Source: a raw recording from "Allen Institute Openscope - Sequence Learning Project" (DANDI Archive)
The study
Head-fixed mice on a running wheel passively watch three 2 s greyscale natural movie clips (A, B, C) while two-photon microscopy images four visual cortical areas at two depths each. Random-order sessions come before and after training on the fixed sequence A-B-C. The study asks whether cortical neurons come to predict a learned sequence, and whether this is common to several areas.

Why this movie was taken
It is one excerpt of many, not chosen for its content, from a random-order session with no earlier training on record, 12 min in. Awake male mouse 695164, 136 days, Cux2-CreERT2;Camk2a-tTA;Ai93: GCaMP6f in upper-layer excitatory neurons brightens when a cell fires. Posteromedial visual cortex (PM), 163 µm deep. Left: fluorescence. Right: same field, dF/F against each pixel's clip median, 0 to +35%; decreases appear black; flickering speckle is noise. 142 frames over 59.32 s (about 0.42 s apart), each averaging 4 raw frames, smoothed; 1.2 µm pixels. Motion-corrected by the authors; no bleaching correction. Onsets (s): B 0.8, 4.8, 12.8, 20.8, 50.9; A 8.8, 16.8, 18.8, 24.8, 28.8, 32.9, 38.9, 46.9, 56.9; C 26.8, 30.9, 36.9, 40.9, 44.9, 48.9, 58.9; otherwise grey. Running is near 0, except about 6 cm/s at 42-45 s and 2 at 45-48 s.

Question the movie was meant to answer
Which cells, if any, change brightness, when, and does this relate to the clips, grey screen or running?

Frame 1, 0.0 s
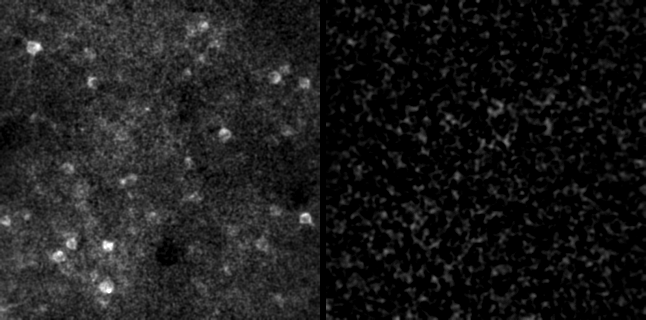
Excitatory neurons of upper-layer posteromedial cortex (PM), a higher visual area, are at or near baseline here, with the mouse still and the screen grey 0.8 s before clip B. These pyramidal cells receive input from primary visual cortex and other areas, and recurrent excitation, inhibition and behavioural state shape their firing. Spikes open voltage-gated calcium channels, and GCaMP6f brightens as it binds the calcium that enters; in other work it rises within about 100 ms and decays over several hundred, so at 0.42 s per frame a brief burst should fill only a few frames.

A few dozen scattered somata stand out, several as rings because the indicator is largely kept out of the nucleus. The haze between them is neuropil, the mesh of dendrites and axons, and the round dark gap among the lower cells is probably a blood vessel. A bright soma need not be firing, since resting brightness also reflects expression level and focus.

The dF/F map shows only speckle, with no soma clearly above its own median, though weak or single-spike activity could be hidden. The clips will test whether particular cells respond to images, to their offset or to running; this mouse has not been trained, so a learned A-B-C prediction is not expected.

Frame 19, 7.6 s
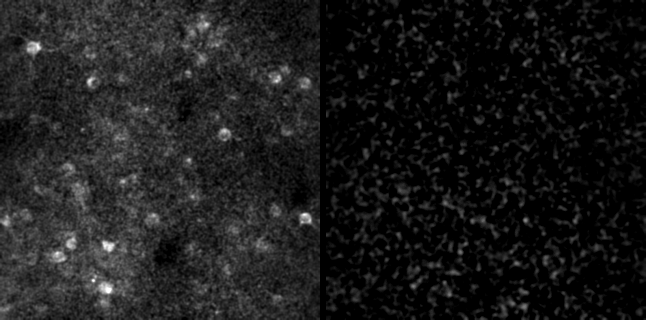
Sparse, brief firing in a few pyramidal cells breaks the quiet, with no population-wide response. About 0.5 s into the first clip B, a soma at the field edge brightens by about a third, enough to saturate the dF/F map, probably from a burst of spikes; a small central soma rises weakly beside it in time. The edge cell fades by 2.1 s, as expected once spiking stops and calcium is cleared. At 2.1 s the bright soma with a visible process, weakly raised at 1.3 s, saturates the map together with several branching dendrites, which fits a strong burst; the dendrites are dark again by 2.5 s while the soma is still raised.

On the grey screen at 3.8 s, a different, normally dim cell beside the upper cluster brightens and stays raised until about 5 s, perhaps an offset response or spontaneous activity. Another dim cell rises around the second B onset.

At 5.5 s, 0.7 s into the second B, the edge cell fires again as strongly as before, for a single frame. Two responses at nearly the same phase of two B clips make B tuning plausible, though two presentations cannot rule out chance. The central soma rises weakly again at 6.7-7.2 s, and by 7.6 s no soma exceeds its median. Running stays near zero, so locomotion does not explain these events.

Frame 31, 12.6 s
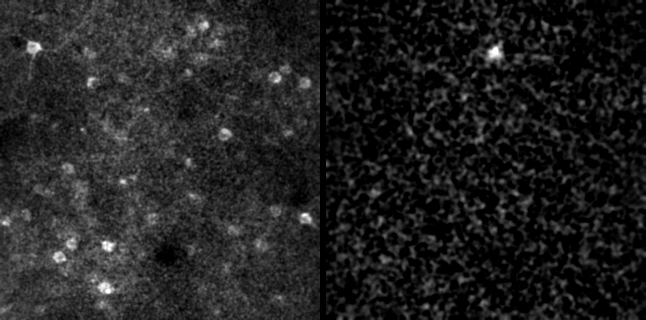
Single pyramidal cells keep firing in turn while their neighbours stay quiet, so the first clip A also evokes no visible population-wide response. The cell beside the upper cluster is faintly raised again at 8.8 s, as grey ends, and is quiet by 9.7 s. At 9.3 and 10.1 s, during the clip, no soma rises clearly.

At 10.5 s, 1.7 s into A, the small central soma that rose weakly at 1.3 and 6.7 s saturates the dF/F map, probably from a strong burst. It is already fading at 10.9 s, about 0.1 s after A ends, and is only weakly raised at 11.4 s. The steepest rise precedes the switch to grey, and visual signals need time to reach PM, so late images of A or chance are better explanations than an offset response. Its decline over two frames fits calcium clearance after spiking stops.

On the next grey screen the cell beside the upper cluster starts to rise at 12.2 s and is bright at 12.6 s, 1.8 s after offset. It is at the position that brightened at 3.8 s, and so far it has risen late in each grey screen and in no clip. Such delays do not fit a prompt offset response; firing released when the clips stop, or spontaneous bursts, would fit better. With the mouse still, running explains neither event.

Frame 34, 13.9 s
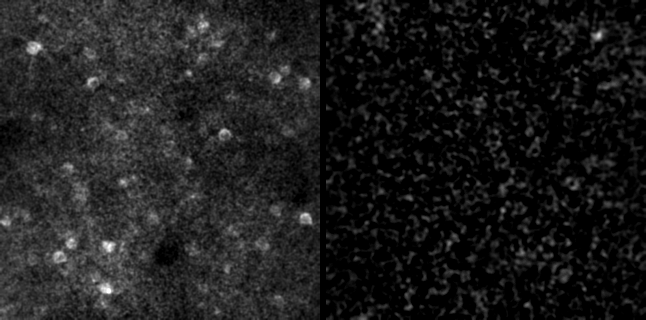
Firing stays sparse as the third clip B begins at 12.8 s, with no population-wide onset response. The upper cell that fired on grey is dimmer at 13.0 s and near baseline by 13.5 s, as calcium is pumped out and GCaMP6f releases it. Its rise preceded the clip, so B did not trigger it.

A bright ring-shaped soma in the lower-left group rises weakly at 13.0 s, remains faintly raised at 13.5 s and is gone by 13.9 s; a small cell near the lower field edge also rises weakly at 13.0 s alone. Probably a few spikes drove each, since most single spikes go undetected in population imaging with this indicator [PMC8060029]. These could be onset responses, but at about 0.2 s after onset, chance firing is just as plausible. At 13.9 s, 1.1 s into B, a usually dim cell near the upper-right corner brightens for one frame, perhaps to a particular image or spontaneously.

The edge cell that fired about 0.5 and 0.7 s into the first two B clips shows no rise at 13.5 s, about 0.7 s into this one, so if it prefers B its response is not reliable. The mouse is still, so running explains none of this.

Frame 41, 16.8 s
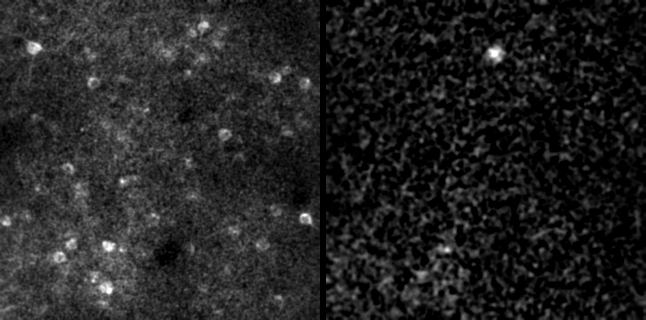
One pyramidal cell near the vessel-like gap fires strongly as clip B ends, probably in a burst. At 14.7 s its soma and several branching dendrites brighten together, which fits calcium entry through voltage-gated channels as spikes back-propagate, perhaps with synaptic input adding to it. By 15.1 s the dendrites have faded while the soma stays bright, probably because thin processes, with more membrane per volume, clear calcium faster; by 16.0 s the soma is quiet too. The rise falls within one averaging window of offset at 14.8 s, so late images of B or the switch to grey could have driven it.

On grey, the dim cell beside the upper cluster brightens at 16.0 s, 1.2 s after offset, and stays raised through 16.8 s, suggesting continued spiking. It occupies the position that lit up at 3.8, 8.8 and 12.6 s, so it has now risen on four grey screens running, each time with a delay, and not during the clips between. That pattern favours firing released when the clips stop over purely random bursts, though four cases are few. Its rise precedes clip A, so A did not cause it. The lower-left neuropil is faintly raised at 16.8 s, too weakly to call an onset response.

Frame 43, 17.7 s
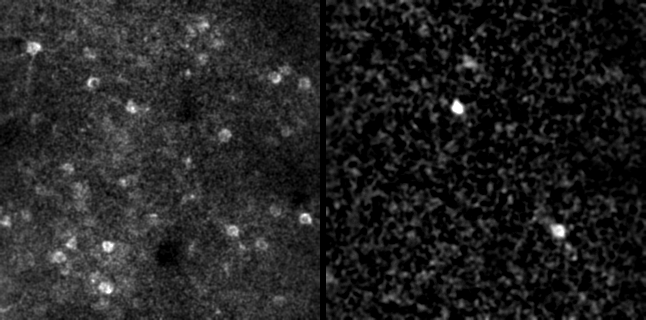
Clip A now coincides with firing in several scattered pyramidal cells, the most active together so far, but still a small minority. At 17.2 s, about 0.4 s into the clip, a small cell in the lower-left group and a soma cut by the field edge brighten clearly, and an upper-right soma more weakly. A small cell beside another lower-left soma, already faintly raised at 16.8 s, is brighter. All have fallen by 17.7 s, when two other cells light up strongly: one left of centre, which saturates the dF/F map, and the cell near the vessel-like gap that fired at 14.7 s.

This turnover within one averaging window would fit cells driven by successive images in the movie, but chance overlap of spontaneous firing is also possible. The whole field is also up to 3% brighter from 16.4 to 17.7 s, but the vessel-like gap brightens too, so this is weak evidence for diffuse neuropil input. No comparable group was noted at 9.3 s, 0.5 s into the first A.

The upper cell is back to baseline by 17.2 s, soon after A began, in keeping with its silence during earlier clips. The mouse remains still.

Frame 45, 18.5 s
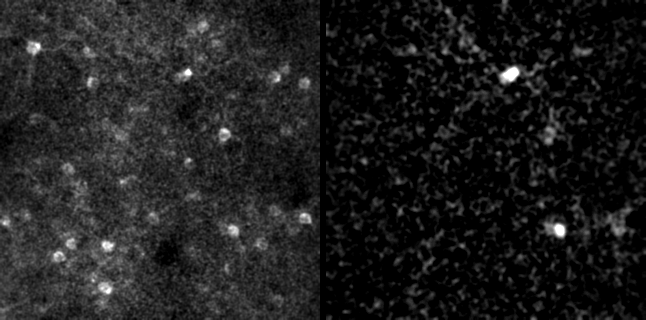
The cell near the vessel-like gap fires more strongly as clip A continues, probably in a burst or a run of spikes across successive averaging windows. Its soma, already raised at 17.7 s, saturates the dF/F map at 18.1 s, 1.3 s into A, while several dendrites light up around it. By 18.5 s the dendrites have faded and only the soma stays bright, repeating the sequence seen from 14.7 s and strengthening the case that this is the same neuron. If so, it fired near the end of B and midway through A, so it is not selective for one clip; shared image features or spontaneous bursting could explain both.

The left-of-centre cell is quiet by 18.1 s, consistent with a brief burst. At 18.5 s, 0.3 s before A ends, a small soma below the upper cluster saturates the map, with a dimmer adjoining patch that may be a neighbour or a process. A ring-shaped soma right of centre rises weakly. Activity thus keeps passing between few cells, with the mouse still.

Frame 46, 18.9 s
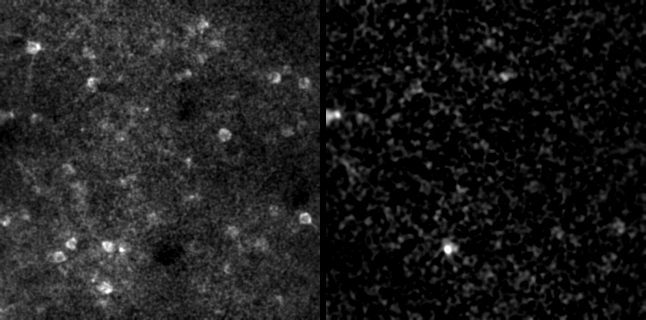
Firing passes to other pyramidal cells as clip A restarts at 18.8 s with no grey gap, again without a population-wide response. A small cell in the lower-left group, beside a bright ring-shaped soma, now saturates the dF/F map, probably after a burst. It is the structure that was weakly raised at 16.8-17.2 s, at the start of the previous A, and not the brighter small cell that fired at 17.2 s. A second cell brightens where it is cut by the field edge, on the opposite side from the edge cell that fired in the first two B clips, so it says nothing about that cell's tuning. This averaging window lies close to the restart, and visual signals need time to reach PM, so the last images of the first A could have driven both cells as easily as the new onset; spontaneous firing is also possible.

The small soma below the upper cluster is only faintly raised, and the cell near the vessel-like gap and the ring-shaped one right of centre are near baseline. Their spiking has evidently stopped or dropped sharply, letting calcium clear. The mouse stays still.

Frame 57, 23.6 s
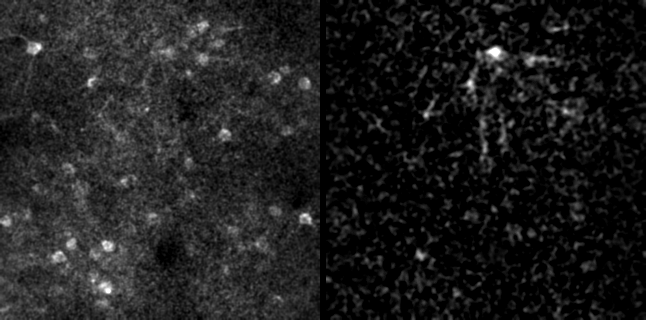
Sparse firing continues through the second A, clip B and the following grey, again without a shared onset response. The cell near the vessel-like gap, active in the previous A, rises again from 19.4 s, 0.6 s into this one, and stays saturated in the dF/F map from 19.8 to 20.6 s, so its spiking was probably sustained. At 20.2 s only short dendrites close to the soma light up, fewer than at 18.1 s. It fades by 21.0 s, then rises weakly at 22.7 s, as B ends, the phase of B at which it fired at 14.7 s. Thin processes at the upper field edge also brighten at 19.8 s, probably from a neuron mostly outside the field.

During B, the lower-edge cell that rose weakly 0.2 s into the previous B fires strongly at 21.0 s, again 0.2 s in. A left-of-centre soma follows at 21.5-21.9 s, about 50 µm from the one active at 17.7 s, and an upper-cluster cell at 22.7 s. The edge cell that fired early in the first two B clips stays silent.

By 23.6 s, 0.8 s into grey, the cell beside the upper cluster brightens with dendrites fanning out, fitting a strong burst. It has now fired on every grey screen since 2.8 s, which strengthens a grey preference. The mouse remains still.

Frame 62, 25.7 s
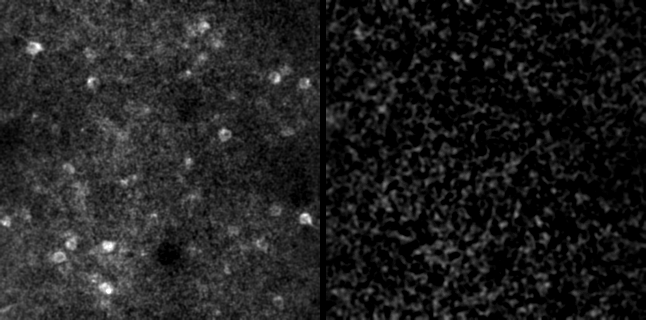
The cell beside the upper cluster fires at least twice across the grey gap, then falls silent as clip A proceeds. Its dendrites fade by 24.0 s while the soma stays bright, and by 24.4 s the soma has dropped to about half. At 24.8 s it rises again with one nearby dendrite faintly lit, which needs new spikes rather than slow clearance, probably fewer than before. This rise coincides with A's onset, but visual signals would have had little time to reach PM, so continued grey-period firing is more likely. It decays through 25.2 s and is near baseline by 25.7 s. As at 13.0-13.5 and 16.8-17.2 s, its firing ends once a clip begins, which suggests that visual input suppresses it.

A bright ring-shaped soma in the lower-left group fires briefly at 24.0 s, just after a small neighbour rose weakly at 23.6 s.

At 25.7 s, 0.9 s into A, no soma stands out. The cell near the vessel-like gap was active at about this phase of both previous A clips but not of the first, so its response to A looks unreliable. The mouse remains still.

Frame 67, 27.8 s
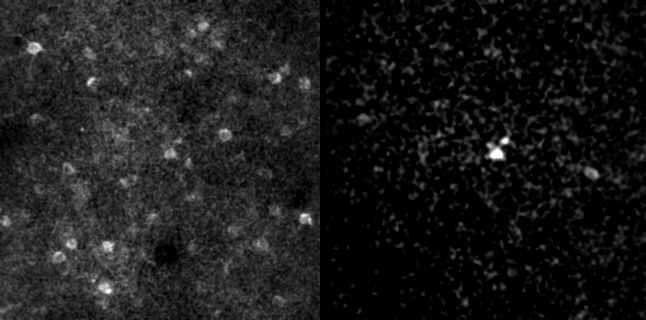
A few pyramidal cells fire around the switch from clip A to the first clip C at 26.8 s, again without a population-wide response. At 26.5 s only small spots below the bright soma with a process rise, perhaps dendrites or an out-of-focus cell. At 26.9 s a usually dim cell in the lower-left group and another near the lower field edge saturate the dF/F map, while an upper-cluster soma rises weakly. The lower-left cell is the small neighbour that rose weakly at 23.6 s. The lower-edge cell is the one raised 0.2 s into two B clips, at 13.0 and 21.0 s; it has now fired just after three stimulus changes but has skipped others. Visual delay makes A's last images at least as likely a drive as C.

The lower-left cell is quiet by 27.3 s, whereas the lower-edge cell stays bright, implying more or later spikes. Both are near baseline by 27.8 s, 1.0 s into C, when a central soma not seen active before lights up strongly with an adjoining spot, probably a dendrite or neighbour, and a dim soma near the edge cell rises weakly. C could drive these, but one presentation cannot exclude spontaneous firing. The mouse remains still.

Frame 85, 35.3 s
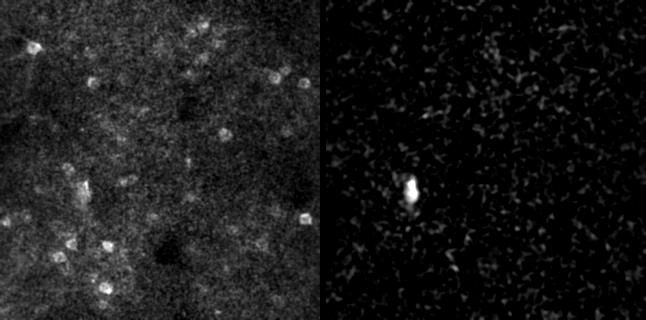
A few pyramidal cells fire as clip C gives way to A, but the alternating A and C clips produce no steady or shared response. At 29.0 s, 0.2 s into A, a ring-shaped soma in the lower-left group saturates the dF/F map with short dendrites lit, fitting a strong burst, and a bright soma below it rises too, staying up at 29.4 s. Late images of C could have driven both as easily as A's onset.

At 30.3 s, 1.5 s into A, an upper-right soma and the cell near the vessel-like gap are weakly raised. That cell fired in two earlier A clips, but its response varies, with no clear rise in the next A. There, at 33.7 s, 0.8 s in, two cells near the lower field edge fire strongly instead, one with processes lit; by 34.1 s only the one at the very edge is still bright.

No soma rises clearly during the second C, and the soma that lit up at 27.8 s stays silent. An elongated left-of-centre soma starts to rise at 34.9 s, as A ends, and fires strongly at 35.3 s on grey. It is not the central cell active at 10.5-10.9 s, which is quiet, so these two events do not make a repeated A-offset response. The mouse remains still.

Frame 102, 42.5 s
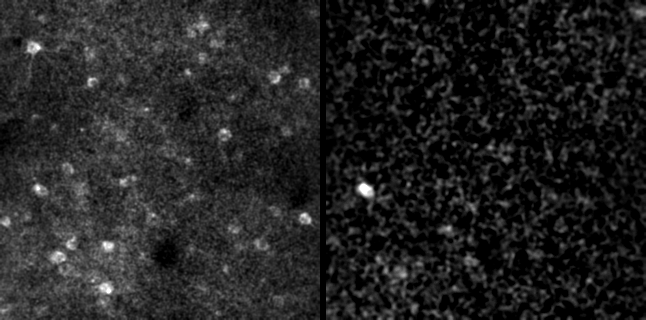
Firing stays sparse through grey, C, A and C, and one cell again prefers grey. The cell beside the upper cluster rises from 35.8 s, 0.9 s into grey, stays up until 37.0 s and is silent by 37.4 s, once C has begun. The elongated left-of-centre cell is quiet by 36.2 s.

An upper-cluster soma rises at 38.7 s, late in C, peaks at 39.1 s just after A begins, and fades by 40.0 s. The small lower-left cell active at 17.2 and 18.9 s fires beside its ring-shaped neighbour at 39.1 s, 0.2 s into A, a phase it has now repeated. At 40.4 s, 1.5 s into A, the central cell of 10.5 s fires weakly, again late in A though it skipped five A clips between.

A dim soma near the edge cell rises weakly at 37.9 and 42.1 s, 1.0 and 1.2 s into C, as at 27.8 s, so a response to mid-C images is plausible; the brighter central soma of 27.8 s does not repeat. From 41.2 s a small lower-left structure brightens with a process below it, and the edge cell rises weakly in C.

Running starts at about 42 s. At 42.5 s a usually dim soma near the opposite edge fires strongly; running, C or chance could explain it. The field is about 2% brighter, no more than at 17.2 s with the mouse still, so it need not reflect arousal.

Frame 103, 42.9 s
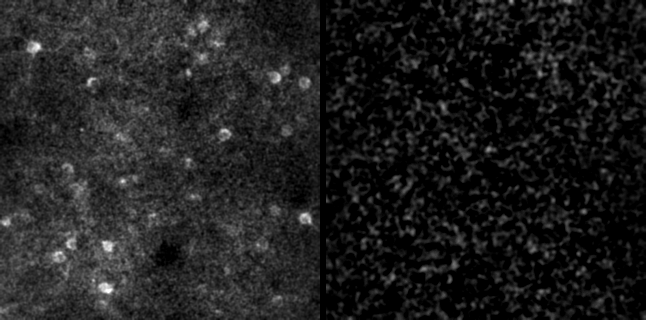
No cell clearly fires at 42.9 s, 2.0 s into clip C and about when it returns to grey, although the mouse is running at about 6 cm/s. The strong signal in the soma near the field edge is gone within one averaging window, so it was probably a short burst whose calcium cleared quickly. Single-frame transients of this size have been common with the mouse still, as in the central soma at 27.8 s and the small lower-left cell at 39.1 s, so the fast loss is not in itself a sign of movement.

The resting picture supports this: the bright somata keep their brightness and outlines, and the process of the bright soma can still be made out, fainter. A large change of focus is therefore unlikely, though a small one cannot be excluded, and the earlier event is best read as real firing whose link to running or C is open.

The faint field-wide rise has also weakened while running continues, and the vessel-like gap had brightened about as much as the tissue, so sustained arousal-driven activity is not supported here.

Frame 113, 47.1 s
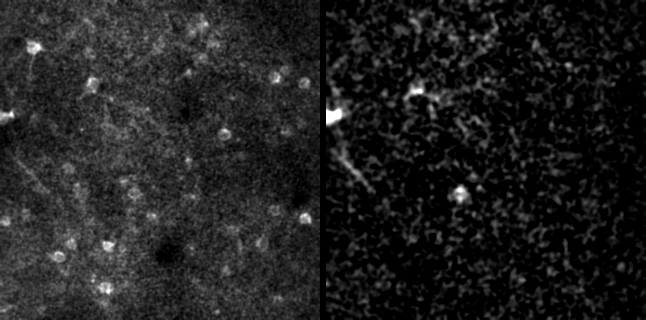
Running does not recruit the population: while the mouse runs on grey, only a few cells are active. The cell beside the upper cluster rises at 43.3 s, 0.4 s into grey, stays moderately raised to 45.0 s and is quiet by 45.4 s, once C is under way; running neither prevents nor clearly strengthens its usual grey-period firing. At 44.2 s a cell near the lower field edge brightens with branching processes and saturates the dF/F map at 44.6 s; it also fired at 33.7 s with the mouse still. Two small spots below the bright soma light up from 44.6 s, before C, and fade over one to two seconds, probably segments of a cell off the focal plane.

The bright soma with a process begins to rise at 45.0 s, around C's onset, fires strongly at 45.4 s with nearby branches lit, and is weakly raised at 45.9 s. The dim soma that rose near the middle of three C clips rises only marginally at 45.9 s.

At 47.1 s, 0.2 s after C switches to A, three cells fire: one cut by the field edge, the one active at 18.9 s just after another A onset; a ring-shaped soma with dendrites lit, fitting a burst; and a soma left of centre. A straight process nearby probably belongs to the edge-cut cell. Most other somata keep their brightness, so this is firing rather than a focus shift. Late images of C, A's onset or chance could have driven it; running has slowed to 2 cm/s.

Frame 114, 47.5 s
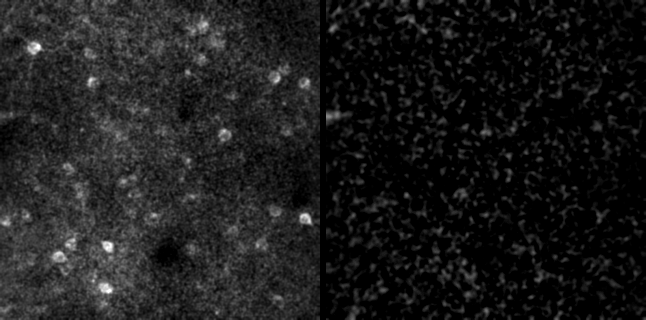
Three pyramidal cells that fired together at 47.1 s fall back almost at once, 0.6 s into clip A, which fits short bursts followed by rapid calcium clearance. The cell cut by the field edge drops from saturation to a weak remnant, the tail expected of the largest transient, while the ring-shaped soma and the left-of-centre soma return to near baseline. Smaller transients have often ended within one averaging window with the mouse still, so their loss together needs no movement.

The straight process near the edge disappears in the same frame, as a dendrite of the edge-cut cell should when its calcium clears; dendrites also faded first in other bursting cells. Resting structure gives no sign of a change in focus: the bright somata keep their brightness and positions, and the descending process of the bright soma is still visible, though fainter. Small shifts in depth cannot be excluded while the mouse runs slowly at 2 cm/s.

No other soma clearly fires now, so neither A nor slow running visibly recruits the population.

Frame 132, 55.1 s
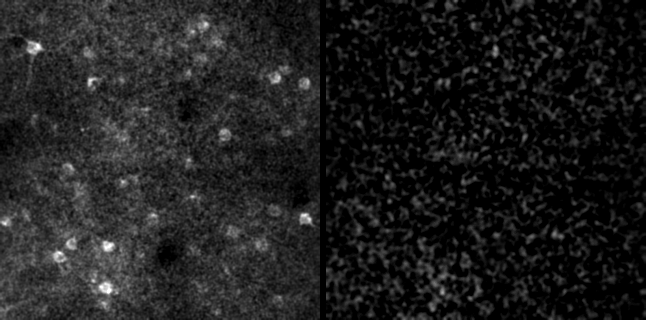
The edge cell fires strongly early in clip B, standing out from a population that remains quiet. Before that, at 48.4 s, 1.5 s into A, the cell near the vessel-like gap fires for one frame with dendrites lit, its fourth A clip with a rise. No cell stands out at 50.1 s, 1.2 s into C, so the dim soma that rose in mid-C fails here.

At 51.3 s, 0.4 s into B, the edge cell saturates the dF/F map together with branches reaching toward the vessel-like gap, which fits a burst with calcium entering its dendrites; a soma along their path may also be active. The branches are dark by 51.7 s while the soma stays bright through 52.2 s, and it is at baseline by 52.6 s. It fired at this phase in the first two B clips and not in the third or fourth, so B tuning is now plausible but unreliable. The small lower-left structure active in C at 41.2 s brightens at 52.2 s, leaving a weak patch for about a second.

On grey, an upper-cluster soma fires at 53.4 s, 0.5 s after B ends, with short processes lit, and is fading at 53.9 s; an offset response or chance could explain it. The cell beside the upper cluster then rises at 54.3-54.7 s, again on grey, and is weak by 55.1 s. The mouse is nearly still.

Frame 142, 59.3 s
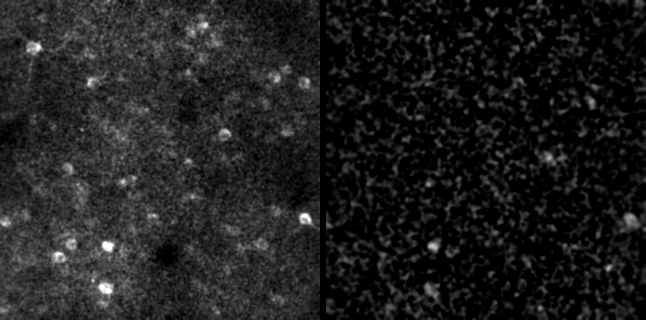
The cell beside the upper cluster fires again on grey, then two lower-left pyramidal cells fire early in clip A. The upper cell rises at 56.0 s, saturates the dF/F map at 56.4 s, 0.5 s before A, and is quiet by 57.2 s. It has now risen on every grey screen since 2.8 s and shown no separate rise in the clips, so grey-biased firing is well supported within this excerpt, though why it fires then is not shown.

At 57.2 s, 0.3 s into A, a ring-shaped soma and a bright soma below it saturate, the lower one with dendrites lit, fitting bursts. The lower cell also fired at 29.0 s, 0.2 s into A, but its partner then was a different ring-shaped soma, so this is not a repeat of the same pair. Grey preceded this clip, so late images of C are not needed to explain it. An early A response of the lower cell is possible but unreliable, since most A clips evoked none.

The ring-shaped soma is near baseline by 57.6 s, the lower one by 58.5 s, when a small upper-right soma or process fires. At 58.9 s the ring-shaped soma of 29.0 s brightens as A ends and is fading at 59.3 s. There, 0.4 s into C, the edge cell rises weakly, as it did 0.3 s into C at 41.2 s; there is no population response. The mouse is still.

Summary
Upper-layer pyramidal neurons in PM combine visual, recurrent and state-related input. Spiking admits calcium, which GCaMP6f reports as a brightening that outlasts the spikes. Activity here stayed sparse: at most moments no soma or only a few rose, usually for one to three frames, while the others stayed near baseline. A cell at the field edge fired at 1.3, 5.5 and 51.3-52.2 s, a bright soma with its dendrites at 2.1 s, and a central cell at 10.5-10.9 s. A cell beside the vessel-like gap fired at 14.7, 17.7-18.5 and 19.4-20.6 s, more briefly at 30.3 and 48.4 s. Around 17-19 s several cells took turns during clip A, without a reliable repeat. A cell beside the upper cluster fired on every grey screen from 2.8 s on. Running brought no sustained recruitment. Resting structure showed no clear focus change at 42.5-42.9 or 47.1-47.5 s, so those brief signals are best read as firing.

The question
The movie answers partly. Individual cells clearly change brightness, and no clip evoked a response across the population. Grey is the clearest relation: the upper cell averaged about 15% above its median on grey (allowing 0.6 s for delay) and about 1% or less below it in each clip, a contrast no circular shift of its trace matched. Clip links are weaker. The edge cell fired 0.4-0.7 s into three of five B clips, with two weaker rises early in C. The vessel-side cell rose in four of nine A clips, but also late in two B clips. A dim soma rose about 1 s into C in three clips, marginally in a fourth. These were picked out afterwards among many cells. Running is not answered by one bout; in other recordings from PM, activity during stimuli often falls with running speed [PMC8967903]. Learned prediction cannot be judged here.

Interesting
1. The upper cell rose 0.4-2 s after each grey onset from 2.8 s and fell silent soon after a clip began. Release from visually driven inhibition, or a cell preferring a uniform screen, could explain this. Confidence is moderate to high for the bias, low for the cause. In the same mouse's PM field three days later, after 500 A-B-C repeats, what is probably the same cell again rose on most grey screens (about 6% on grey, -1% in clips). Test whole sessions, varying the contrast and duration of the blank screen.

2. Dendrites faded before somata at 14.7-15.1, 18.1-18.5, 23.6-24.0 and 51.3-51.7 s. Thin processes may clear calcium faster, or their weaker signals may sink into noise sooner. I am fairly sure of the order, less of the cause. Fast imaging with normalised decay fits would separate these.

3. The edge cell's three strong events all came at nearly the same phase of B, yet two B clips evoked none. It may respond to one B image with variable gain, or depend on gaze or state. Confidence is low to moderate with five presentations. Test trial-by-trial reliability over the session, with eye tracking.

